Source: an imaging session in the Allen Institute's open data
# Sprinting with the VIP cells quiet: a pause after reward in four visual areas

VIP interneurons in mouse visual cortex are best known for switching on when the animal runs. In this mouse they were close to their quietest during some of its fastest running. After a water reward she typically drank for about three seconds, sprinted for about three more, and then slowed to a trot. Her VIP cells shut down during the drink and stayed low through the sprint. They came back as she slowed, roughly when the task could next offer a reward.

The pause appeared in all four visual areas recorded. The content of the scene, by contrast, acted on the cells locally, and a film drove two of the areas in opposite directions. The session therefore shows one cell type under two kinds of control: a shared signal tied to the animal's routine, and a visual signal that differs from one patch of cortex to the next.

## The cells and the task

VIP cells, named for the vasoactive intestinal peptide they contain, are inhibitory neurons whose main targets are other inhibitory neurons, the somatostatin (SST) cells. SST cells inhibit the dendrites of pyramidal cells and also inhibit VIP cells in return. Active VIP cells can thus release pyramidal cells from inhibition. Other work has shown that they receive cholinergic input from the basal forebrain and help to enlarge visual responses during running (Fu et al., 2014).

Here 55 VIP cells were imaged together in an adult female mouse, about 170 µm deep in layer 2/3. There were 23 in primary visual cortex (V1), 11 in the lateromedial area (LM), 9 in the anterolateral area (AL) and 12 in the anteromedial area (AM). Activity is given as the percentage by which a cell's calcium fluorescence exceeded its own quiet baseline (ΔF/F).

The mouse was already trained, and the eight photographs she saw were familiar. For an hour, one picture flashed for a quarter of a second every 0.75 s, with grey in between. She earned water by licking when the picture changed. Licking too early postponed the change, which never came within 3 s of a lick or 7.5 s of the previous change. On 186 occasions a flash was omitted. She caught 163 of 235 changes (69%), licked at 5 of 34 sham changes (15%), and ran for 83% of the hour. Five minutes of grey screen came before and after the task, and ten showings of a 30-second film ended the session.

## 1. After a reward, running no longer brings high VIP activity

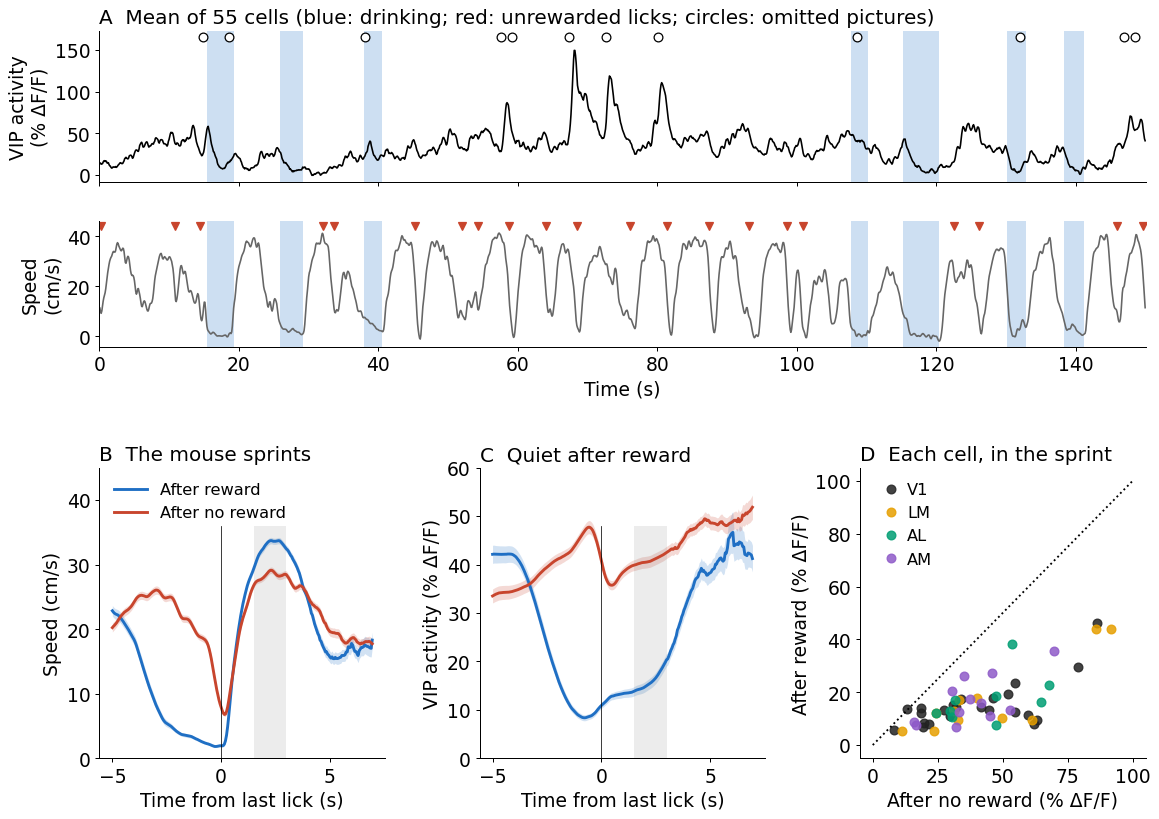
Outside the task the cells behaved as expected. On the final grey screen they averaged 69% while the mouse ran and 10% once she stopped, and 48 of the 55 were more active during running.

In the task, reward was followed by a steep fall, from 44% just before the change to 9% two to three seconds after the water arrived. The fall was significant in 52 cells. Only two cells, both in AM, were raised in the first half second, and their rise began before the water came. This differs from mice learning an auditory task, in which reward activated most VIP cells across the cortex (Szadai et al., eLife 2022). Perhaps a fully expected reward no longer recruits them.

The mouse stopped to drink, so the fall alone is no surprise. But she then sprinted, as she also did after unrewarded licks (panels B and C). Between 1.5 and 3 s after her last lick she ran at 33 cm/s following a reward and 28 cm/s following an unrewarded lick. Yet the cells averaged **16% after reward and 41% after no reward**, over 140 and 242 sprints. The difference was significant in 54 of 55 cells and similar in all four areas (panel D). Among sprints faster than 33 cm/s the values were 10% and 32%.

Across the task, activity peaked at 44% for speeds of 15–25 cm/s and dropped to 24% above 35 cm/s. Long after a reward it still dropped, from 50% to 34%. On the opening grey screen there was no such drop at high speed.

Several simple explanations fail. The pupil was as wide in the quiet sprints as in the active ones. A new picture was not enough, since about six seconds after a missed change the cells stood at 48%, against 18% after a caught one. The surrounding tissue showed less than a tenth of the cells' difference, and sideways brain movement was similar in the two kinds of sprint. The gap held in each third of the hour, though the pause grew shallower in the last third, when the mouse ran more slowly and caught fewer changes.

One rival remains. Rewarded stops were long and unrewarded ones brief, so the cells might simply recover slowly from any long stop. Running over the preceding several seconds predicted 43% of the variance in held-out population activity, compared with 26% for current speed, and adding reward times raised this only to 49%. Against that rival, the cells can restart quickly. When the mouse set off after a 66-second rest, they went from 5% to 63% within about two seconds. After seven unrewarded long stops, that rest included, they reached 56%, compared with 17% after rewarded ones. But those seven restarts were slow and came in the second half of the task, and similarly slow, late restarts after reward gave a rise that was not clearly smaller.

The safest reading is that the pause belongs to the whole routine of drinking and then sprinting, and the water itself need not be the cause. A plausible mechanism, not measured here, is a temporary drop in a widely broadcast input such as acetylcholine.

## 2. The cells return as the mouse slows, timed from her last lick

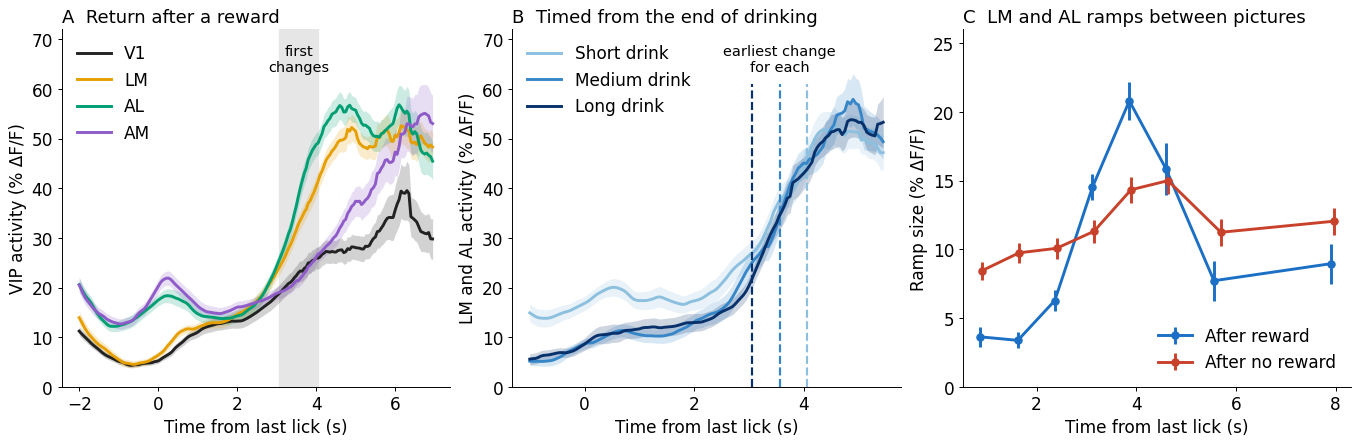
After a reward, running reached half its peak speed 0.7 s after the last lick. The VIP population reached half its recovery at 3.7 s, three seconds later. By 5–6 s, on trials where she had not yet licked again, the mouse had slowed from a peak of 34 cm/s to 16 cm/s, and the cells were back at 42%.

LM and AL returned abruptly, with midpoints at 3.5 s (panel A). V1 had the same midpoint but a shallower rise. AM followed at 4.9 s, but its cells varied enough that the lag may not hold for AM in general.

The return was timed from the end of drinking, which was also the start of the sprint, and not from the arrival of water. Short, medium and long drinks, lasting 2.7, 3.4 and 4.1 s, were all followed by an LM and AL midpoint about 3.5 s after the last lick (panel B). Trial by trial, a later return went with later braking (rank correlation 0.47 over 122 trials).

The same timing appeared in the small ramps that VIP cells make in the grey gap before each picture. In LM and AL these measured about 3% early in the sprint and 21% four seconds after the last lick (panel C). Part of that peak reflects the general recovery. However, ramps also grew after unrewarded licks, from about 10% to 15%, peaking at four to five seconds.

This is roughly when changes start to arrive, and the mouse acted as if she knew it. After a reward, her chance of licking at an unchanged picture rose from 5% per flash early in the sprint to 25% at around 4.5 s. One guess is that the cells carry a readiness signal, withdrawn while nothing can be earned. But they did not keep the task's clock. The earliest change came 4.1 s after a short drink and 3.1 s after a long one, and the return did not shift with it (panel B). The cells could simply be following the motor routine that fills the wait.

## 3. A missing picture releases the cells, by an amount that depends on state

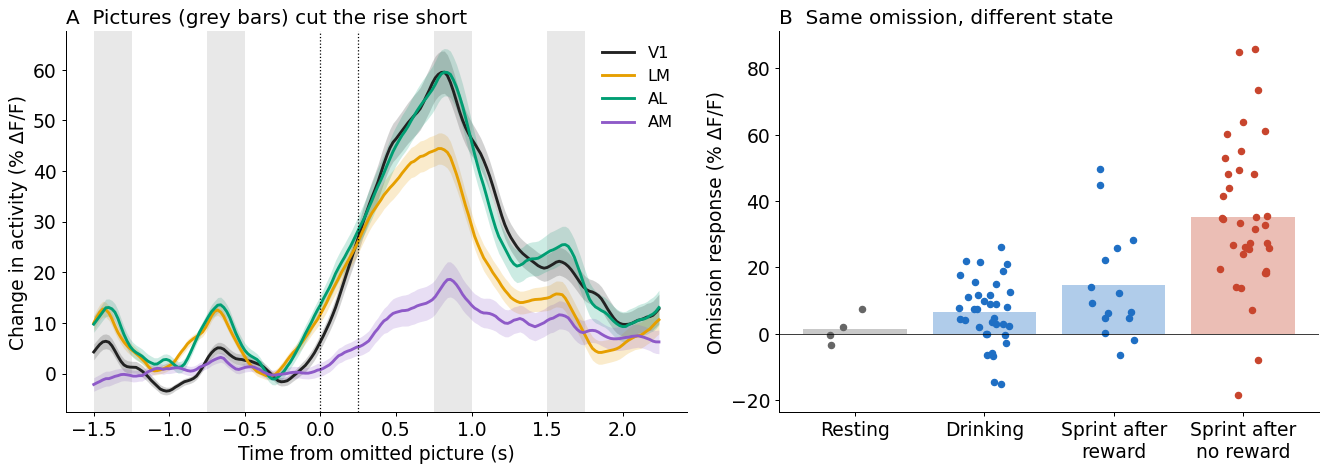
VIP cells are known to be suppressed by familiar pictures and to ramp up when one is omitted (Garrett et al., eLife 2020). These cells did both. In V1, LM and AL, activity began to climb about 0.2 s after each picture ended and turned down within about 0.1 s of the next one appearing. Without that next picture, the climb continued (panel A). Omissions significantly raised 49 of the 55 cells, including all 23 in V1.

Much of the response looks like release from suppression. In AL, fluorescence rose at about 50% per second both just before and just after the picture was due. V1 and LM were also already rising, but the slope then doubled in V1 and grew by about half in LM, so an added signal of surprise is possible there. The cells with the largest omission responses tended to be those that preferred minutes of plain grey to the picture stream (rank correlations of about 0.6 and 0.3 for the two grey periods). Electrical recordings in the same task found uninterrupted ramps in visual cortex (Nitzan and Buzsáki, Science Advances 2025).

What this session adds is how strongly the mouse's state scaled that release (panel B). An omission added **35% during a sprint after no reward, 15% during a sprint after reward and 7% during drinking**, based on 37, 15 and 36 omissions. The two kinds of sprint differed reliably (p = 0.001). Four omissions that fell while the mouse rested added almost nothing. The pause after reward therefore weakens the cells' calcium response to a visual event, by about the same factor as it lowers their background level.

A simple circuit would account for this. Each picture would recruit inhibition onto VIP cells, perhaps from SST cells, and removing the picture would uncover whatever excitatory drive is present. When that drive is low, there is little to uncover.

## 4. AM shares the pause but follows the pictures weakly and unevenly

With the mouse running and no recent reward, omissions added 50% in V1, 34% in LM and 43% in AL, but only 13% in AM. The swing in population activity with each ordinary flash was 11%, 15% and 16% in the first three areas and 3% in AM. That last figure partly reflects cancellation. Single AM cells swung by a median of 5%, against 9% in V1, but some peaked as the picture appeared and others just after it ended.

The AM cells were not simply weak or poorly recorded. Their average level while the mouse waited was 45%, within the 39–51% range of the other areas. Their pause after reward was about as deep, 17% against 38% in the two kinds of sprint. Their omission responses were mixed: eight rose, while two fell, the only such cells in the session. Even the median AM cell had at most a third of the omission response of the median V1 cell.

The shared drive thus seems to reach AM in full, while suppression by pictures is weaker and less uniform there. With one field of 12 cells, this could reflect the area or the part of visual space that the field represents.

## 5. Higher VIP activity did not mean better detection

If VIP cells open the cortex to visual input, the mouse should catch more changes when they are active. She did not. While she was running, population activity just before a change averaged 43.6% for 162 caught changes and 43.5% for 65 missed ones. A randomly chosen hit had the higher value 51% of the time (95% interval 43–60%), where 50% is chance. The pattern across all 55 cells did not predict the outcome beyond chance either.

The pause gave a second test. Changes that came within 8.5 s of the previous reward found the cells only partly recovered, at 27% compared with 48% for later changes. The mouse caught 69% of the early changes and 72% of the later ones.

Omissions gave a third. When she had been waiting for 3–10 s, she licked at 48% of pictures that followed an omission, against 15% of ordinary repeats. The size of the VIP omission response did not predict which ones.

There was one hint in the other direction. The last ramp in LM was larger before hits (p = 0.04), but this appeared in only one of four areas and did not extend to false alarms. The picture itself mattered far more: hit rates ranged from 23% to 87% depending on which one appeared. For these familiar pictures, the overall level of VIP activity was apparently not what limited performance.

## 6. A film drives V1 cells as a block and AL the opposite way

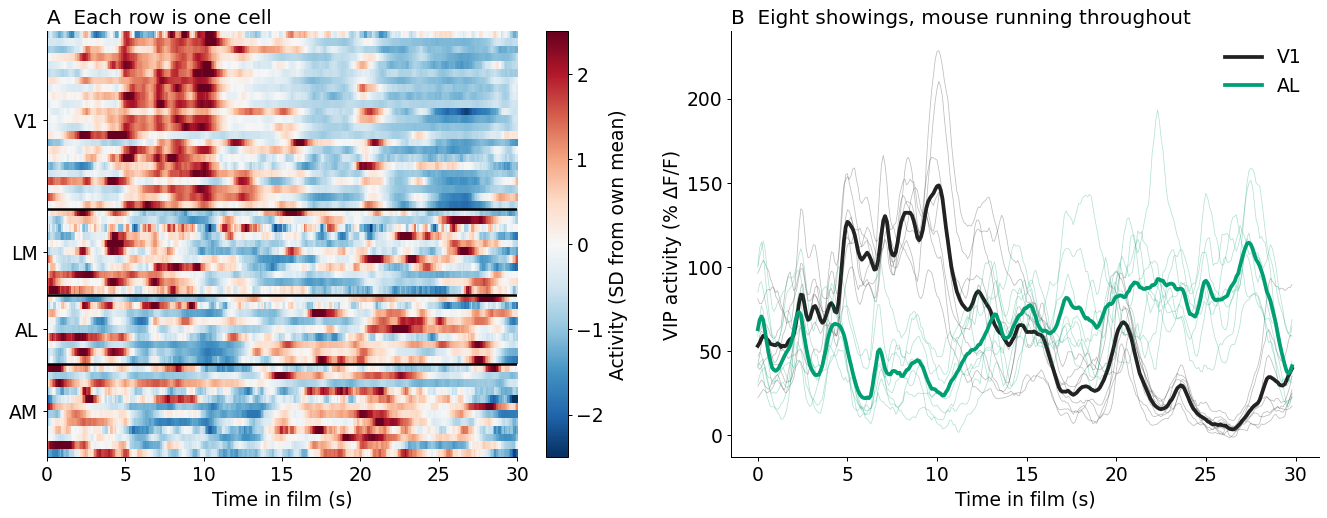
Over the last eight showings the mouse ran steadily, and 54 of 55 cells followed the film reliably. A typical V1 cell repeated its time course with a correlation of 0.70 between showings, compared with 0.24–0.34 in the other areas. V1 cells also resembled each other, with a median correlation of 0.63 between their time courses. Within the higher areas that figure was 0.10–0.20 (panel A).

The V1 population averaged 121% between seconds 5 and 11 of the film, and 14% between seconds 22 and 28. AL did the reverse, at 34% and 89% (panel B). Running speed was 27 and 28 cm/s in the two stretches. From moment to moment, the two populations rose and fell together during the task (correlation +0.63) but were **opposed within a showing (−0.53 on average)**. Their averaged time courses correlated at −0.80. The sign was negative in all eight showings and in seven of the nine AL cells. State probably still set the scale: in the first showing, with the mouse standing still, V1 reached only 50% in its favoured stretch.

Still pictures also left a local signature. The sustained level of 49 cells depended on which picture was being repeated, and 14 of the 23 V1 cells were most active with the same one. That picture held V1 at 54%, against 35% for the others, while raising AL less and LM and AM not at all. Ten V1 cells rose just after it appeared, so suppression by familiar pictures was not universal.

VIP cells in V1 are known to prefer weak contrast and to be suppressed by strong contrast (Millman et al., eLife 2020). One guess is that neighbouring cells share a view of one part of the screen and respond together to its contrast. The V1 and AL fields may have been viewing different parts. Receptive fields were not mapped, so their opposition is not evidence that one area inhibits the other.

## 7. Neighbours fluctuate together, and one cell runs against the rest

Beyond what pictures, rewards and running explained, the cells still shared fluctuations. Pairs within V1 correlated at 0.33, pairs within each higher area at 0.16–0.18, and pairs in different areas at 0.13. Within a field, correlation declined modestly with distance (p = 0.03). From pairs under 75 µm apart to pairs over 250 µm apart, it fell from 0.37 to 0.28 in V1 and from 0.20 to 0.14 elsewhere. In the higher areas, then, a VIP cell was only slightly more like its neighbours than like a cell in another area. V1 had a substantial local component, which could come from common input or from coupling among the VIP cells.

Every cell responded to at least one feature of the picture stream, although cells that never became active would probably have gone undetected.

One AM cell inverted several rules. On the final grey screen it averaged 149% while the mouse rested and 35% while she ran. It was the only cell that stayed elevated throughout drinking, and omissions lowered it, though like the others it was quieter in sprints after reward. Its bursts came while the wheel was still, and the surrounding tissue hardly changed, so brain movement is an unlikely cause. VIP cells include several molecular subtypes, and this may be a member of one with a different response to arousal.

## What to take from one mouse

In this practised mouse, running speed alone was a poor guide to VIP activity. At the same speed, the cells were two to three times less active if she had just stopped to drink. That state was shared across four areas, while responses to the content of the scene were local. The roles of acetylcholine and SST cells are inferences from other work, and readiness is a guess. Varying the wait after reward, and including long stops without water, would show whether the cells follow the reward, the routine or the expectation of the next change.

